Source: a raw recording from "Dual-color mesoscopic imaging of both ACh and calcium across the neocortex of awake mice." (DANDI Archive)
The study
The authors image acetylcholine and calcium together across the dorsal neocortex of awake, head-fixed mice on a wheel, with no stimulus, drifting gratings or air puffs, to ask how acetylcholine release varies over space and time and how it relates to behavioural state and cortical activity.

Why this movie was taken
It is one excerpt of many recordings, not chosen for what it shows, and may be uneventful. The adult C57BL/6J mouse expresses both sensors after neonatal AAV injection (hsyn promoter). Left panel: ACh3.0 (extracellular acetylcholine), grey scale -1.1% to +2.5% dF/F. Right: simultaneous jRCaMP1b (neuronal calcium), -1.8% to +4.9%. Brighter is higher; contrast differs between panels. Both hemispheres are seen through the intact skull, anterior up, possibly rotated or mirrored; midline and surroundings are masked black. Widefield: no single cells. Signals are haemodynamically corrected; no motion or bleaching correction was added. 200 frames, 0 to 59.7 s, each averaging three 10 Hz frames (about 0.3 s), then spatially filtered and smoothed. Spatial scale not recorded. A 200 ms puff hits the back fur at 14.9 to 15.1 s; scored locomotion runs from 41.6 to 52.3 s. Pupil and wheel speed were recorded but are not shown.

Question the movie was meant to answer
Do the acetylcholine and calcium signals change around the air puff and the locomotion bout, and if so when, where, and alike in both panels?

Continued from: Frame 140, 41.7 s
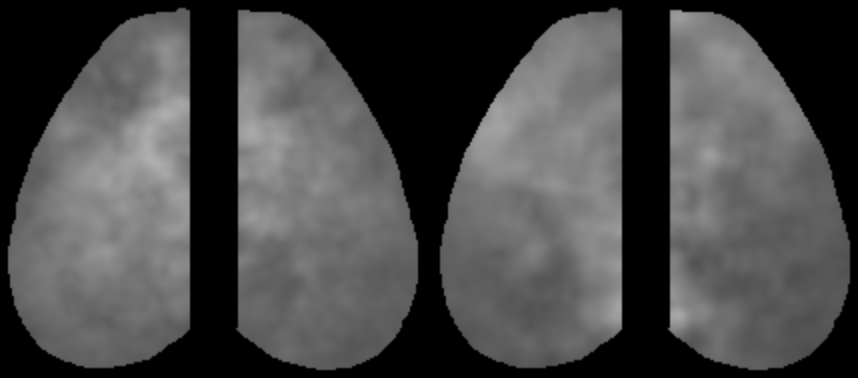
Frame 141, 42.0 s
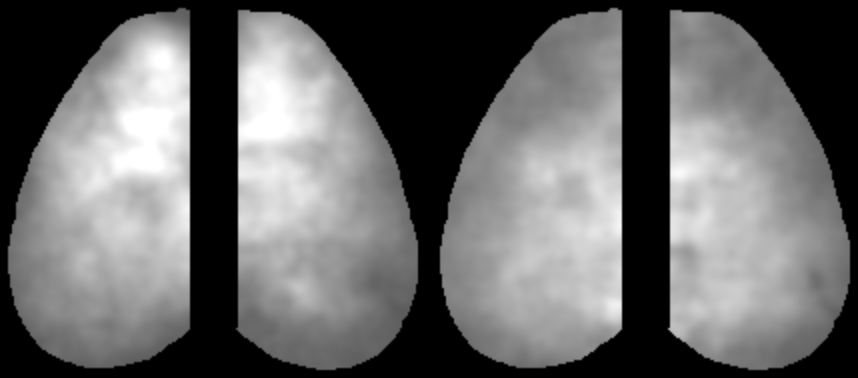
The basal forebrain probably releases acetylcholine strongly as running gets under way, about 0.4 s after the scored onset. ACh3.0 more than doubles in one 0.3 s step to about 2%, reaching the top of its scale (2.5%) in patches of medial frontal to somatomotor cortex in both hemispheres. Frontal cortex now matches the puff peak, while medial parietal cortex, at about 1.5%, is weaker than after the puff. Self-generated running therefore seems to engage much the same cholinergic output as the puff and the spontaneous pulses, tilted somewhat further forward.

Cortical neurons follow another map: jRCaMP1b rises to about 3 to 3.4% across somatomotor, medial parietal and retrosplenial cortex and nearly 2% in lateral parietal cortex. Medial frontal neurons also become more active, from about 1.2 to 1.7%, and only the frontolateral activity eases slightly, to about 1.3%. Limb and trunk feedback, and running-related drive to posterior areas, could produce this. Frontal acetylcholine thus climbs together with frontal firing, and a shared brain movement cannot be excluded. The different maps argue against movement as the whole cause. Whether release outlasts this onset remains open.

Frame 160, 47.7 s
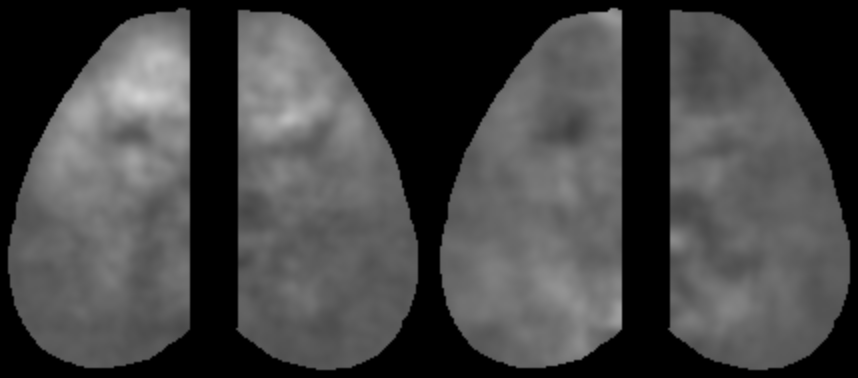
Running keeps both acetylcholine and cortical firing raised, with acetylcholine held up mainly in frontal cortex. ACh3.0 is still about 1.8% in medial frontal and 1.4% in medial parietal cortex at 42.9 s. It then settles near 1 to 1.5% in frontal cortex of both hemispheres through 47.1 s and about 0.9% now, while parietal cortex swings between zero and about 0.8%. That far outlasts the puff pulse, which was gone in about 1.2 s, so slow clearance alone cannot explain it. Basal forebrain neurons projecting frontally probably keep firing. In other work cholinergic axons in mouse visual cortex stay active throughout running (PMC11281783), so a blood-volume rise could be masking posterior acetylcholine here.

Neuronal calcium stays above baseline across the sheet, waxing and waning with a posterior weighting: about 3.8% in medial parietal cortex at 42.6 s, 1.1% at 45.0 s, a second surge to about 3.1% at 46.2 s, and 0.5% now. Frontal calcium is raised too, up to about 2.2%, so local firing may accompany the frontal release. Fluctuating stride, whisking or visual and body feedback may drive the surges, while small dark patches shared by both signals suggest vessels or brain motion.

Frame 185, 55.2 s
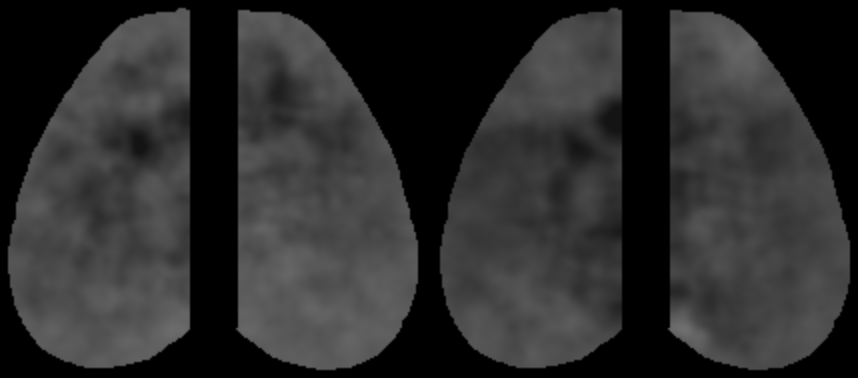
Frontal acetylcholine release lasts almost to the end of the run and then collapses. ACh3.0 stays near 0.9 to 1.4% in medial frontal cortex of both hemispheres through 51.9 s, dipping briefly to about 0.65%, is about 0.6% at 52.2 s, and is below zero by 52.5 s, 0.2 s after scored locomotion stops. Frontally projecting basal forebrain neurons probably stop firing as running ends, while acetylcholinesterase clears what remains. Parietal ACh3.0 peaks again at about 1.2% at 49.2 s, so posterior release was not only an onset pulse.

Neurons surge with that parietal peak: jRCaMP1b reaches about 3.4% in medial parietal cortex and above 4% locally in posterior cortex at 48.9 s. It then stays at roughly 1 to 2% through 51.3 s and falls to near baseline in parietal cortex at 51.6 s, about 0.7 s before the run is scored as over. Both signals therefore follow the bout, with calcium dropping slightly earlier, perhaps as stride and sensory feedback slacken.

Both signals are low by 54.0 s and only partly recovered now, calcium mainly behind frontal cortex. A shared post-run lull could do this; leftover blood-volume signal may deepen it, especially for ACh3.0.

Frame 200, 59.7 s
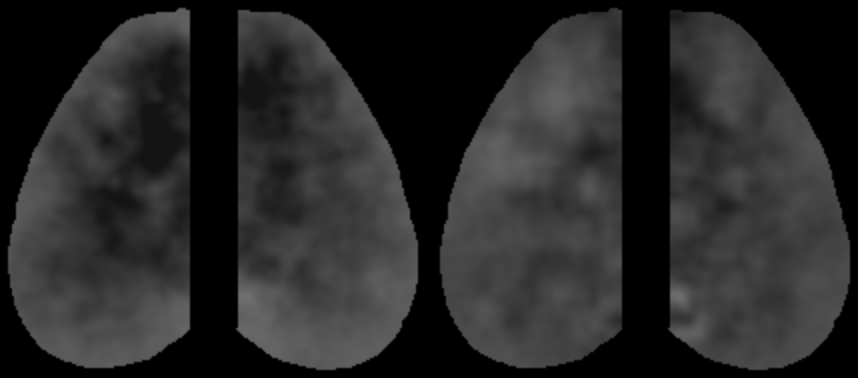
The basal forebrain probably delivers another brief acetylcholine pulse, about 4 s after scored running stops, so strong release does not require locomotion. Both signals first sink medially at 55.8 s. ACh3.0 then rises in one step at 56.4 s, to about 0.6 to 0.8%, and peaks at 56.7 s at about 1.3% in medial frontal cortex, while jRCaMP1b peaks further back, at about 1.5% in medial parietal cortex and above 2% locally. Both are near or below baseline by 57.3 s. This repeats the split between forward acetylcholine and parietal calcium seen at run onset, and suggests a shared arousal or unscored movement; the pupil is still about 250% of its session median.

Both signals then plunge: at 57.9 s calcium is about -1.6% in medial parietal cortex, with patches at the floor of its scale, and ACh3.0 about -0.9% in somatomotor and parietal cortex. Calcium partly recovers to about -0.7% parietally, while ACh3.0 stays low and is now at its floor in medial frontal patches. Reduced tonic release and firing could contribute, but prolonged blood-volume signal after the run is at least as likely. Over the recording, the puff evokes a brief response in both signals, whereas the run raises both for about 10 s, acetylcholine most steadily in frontal cortex and calcium more posteriorly and unevenly.

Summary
Basal forebrain neurons send cholinergic axons throughout the dorsal cortex, where acetylcholine changes how readily circuits respond. Here acetylcholine mostly arrived in brief bilateral pulses, strongest in medial frontal to parietal cortex. Clear ones came at 3.9, 12.3, 33.0 and 56.7 s, and smaller ones at 1.5, 18.3, 31.2, 36.3 and 40.5 s, without a puff or scored running at those moments. The puff evoked a similar pulse at 15.0 s, which peaked at about 2% at 15.3 s and had gone by 16.2 s. Running began with a strong pulse at 41.7 to 42.3 s, then acetylcholine stayed near 1 to 1.5% in frontal cortex until about 52 s and was below baseline by 52.5 s.

Neuronal calcium rose with the larger pulses, but further back, in medial parietal to retrosplenial cortex, and usually fell sooner. During the run it stayed above baseline, surging and easing. Between pulses it shifted between frontolateral and parietal areas while acetylcholine changed little. Shared arousal probably recruits both systems, while sensory, motor and local circuits shape calcium separately. Brain motion and leftover blood-volume signal may contribute to sharp steps and medial dips; fine mottling is shared by the two signals, and GFP without any sensor changes at running onset in widefield imaging (PMC12119086).

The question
The movie answers it partly. Both signals change around both events, but not alike. At the puff (15.0 to 15.6 s) calcium reaches its scale top in medial parietal to retrosplenial cortex and declines first, while acetylcholine spreads further forward, peaks one step later and lasts slightly longer. At run onset (41.4 to 42.0 s) frontolateral calcium leads by one step and then both signals rise widely. Through the run, frontal acetylcholine is a fairly steady plateau, whereas calcium stays raised but uneven, with peaks of 3 to 4% in medial parietal cortex at 42.6, 46.2 and 48.9 s, and drops at about 51.6 s, slightly before acetylcholine.

The onset order at the puff is unresolved at 0.3 s. Another mouse given the same puff without running showed the same joint step and return within about 1.2 s, which supports a puff effect. The frontal plateau is less secure: in another recording of this mouse a 13 s run brought no such plateau. With one puff, one run and similar unprompted pulses, for example at 12.3 s, cause cannot be firmly assigned.

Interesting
1. Acetylcholine pulses recur without scored running and resemble the puff response; the 12.3 and 15.0 s maps are nearly identical. They could be arousal events or small facial or body movements that trigger a common basal forebrain output; in other work brief facial twitches are followed by acetylcholine transients (PMC13251989). I am confident they occur, but unsure of the cause. Aligning many pulses to pupil, whisker and fine wheel traces would test this.

2. Frontolateral calcium rises while medial parietal calcium falls, at 24.3, 25.2 and 41.4 s, without an acetylcholine pulse. Orofacial motor or sensory circuits may be engaged separately from arousal. I am moderately confident of the pattern and have low confidence in its meaning. Face video, with silencing of orofacial cortex or its thalamic input, would test it.

3. Acetylcholine often sits below baseline, at about -0.4 to -0.6% medially after pulses but also in spells with no preceding pulse, and near -0.9% after the run and again by 59.7 s. Cholinergic neurons may pause, or delayed blood volume may darken the sensor. Only the post-run low is clearly deeper than the usual swings. I favour a substantial vascular share, with low to moderate confidence. An acetylcholine-insensitive ACh3.0 mutant, alongside recordings from cholinergic axons, would separate the two.

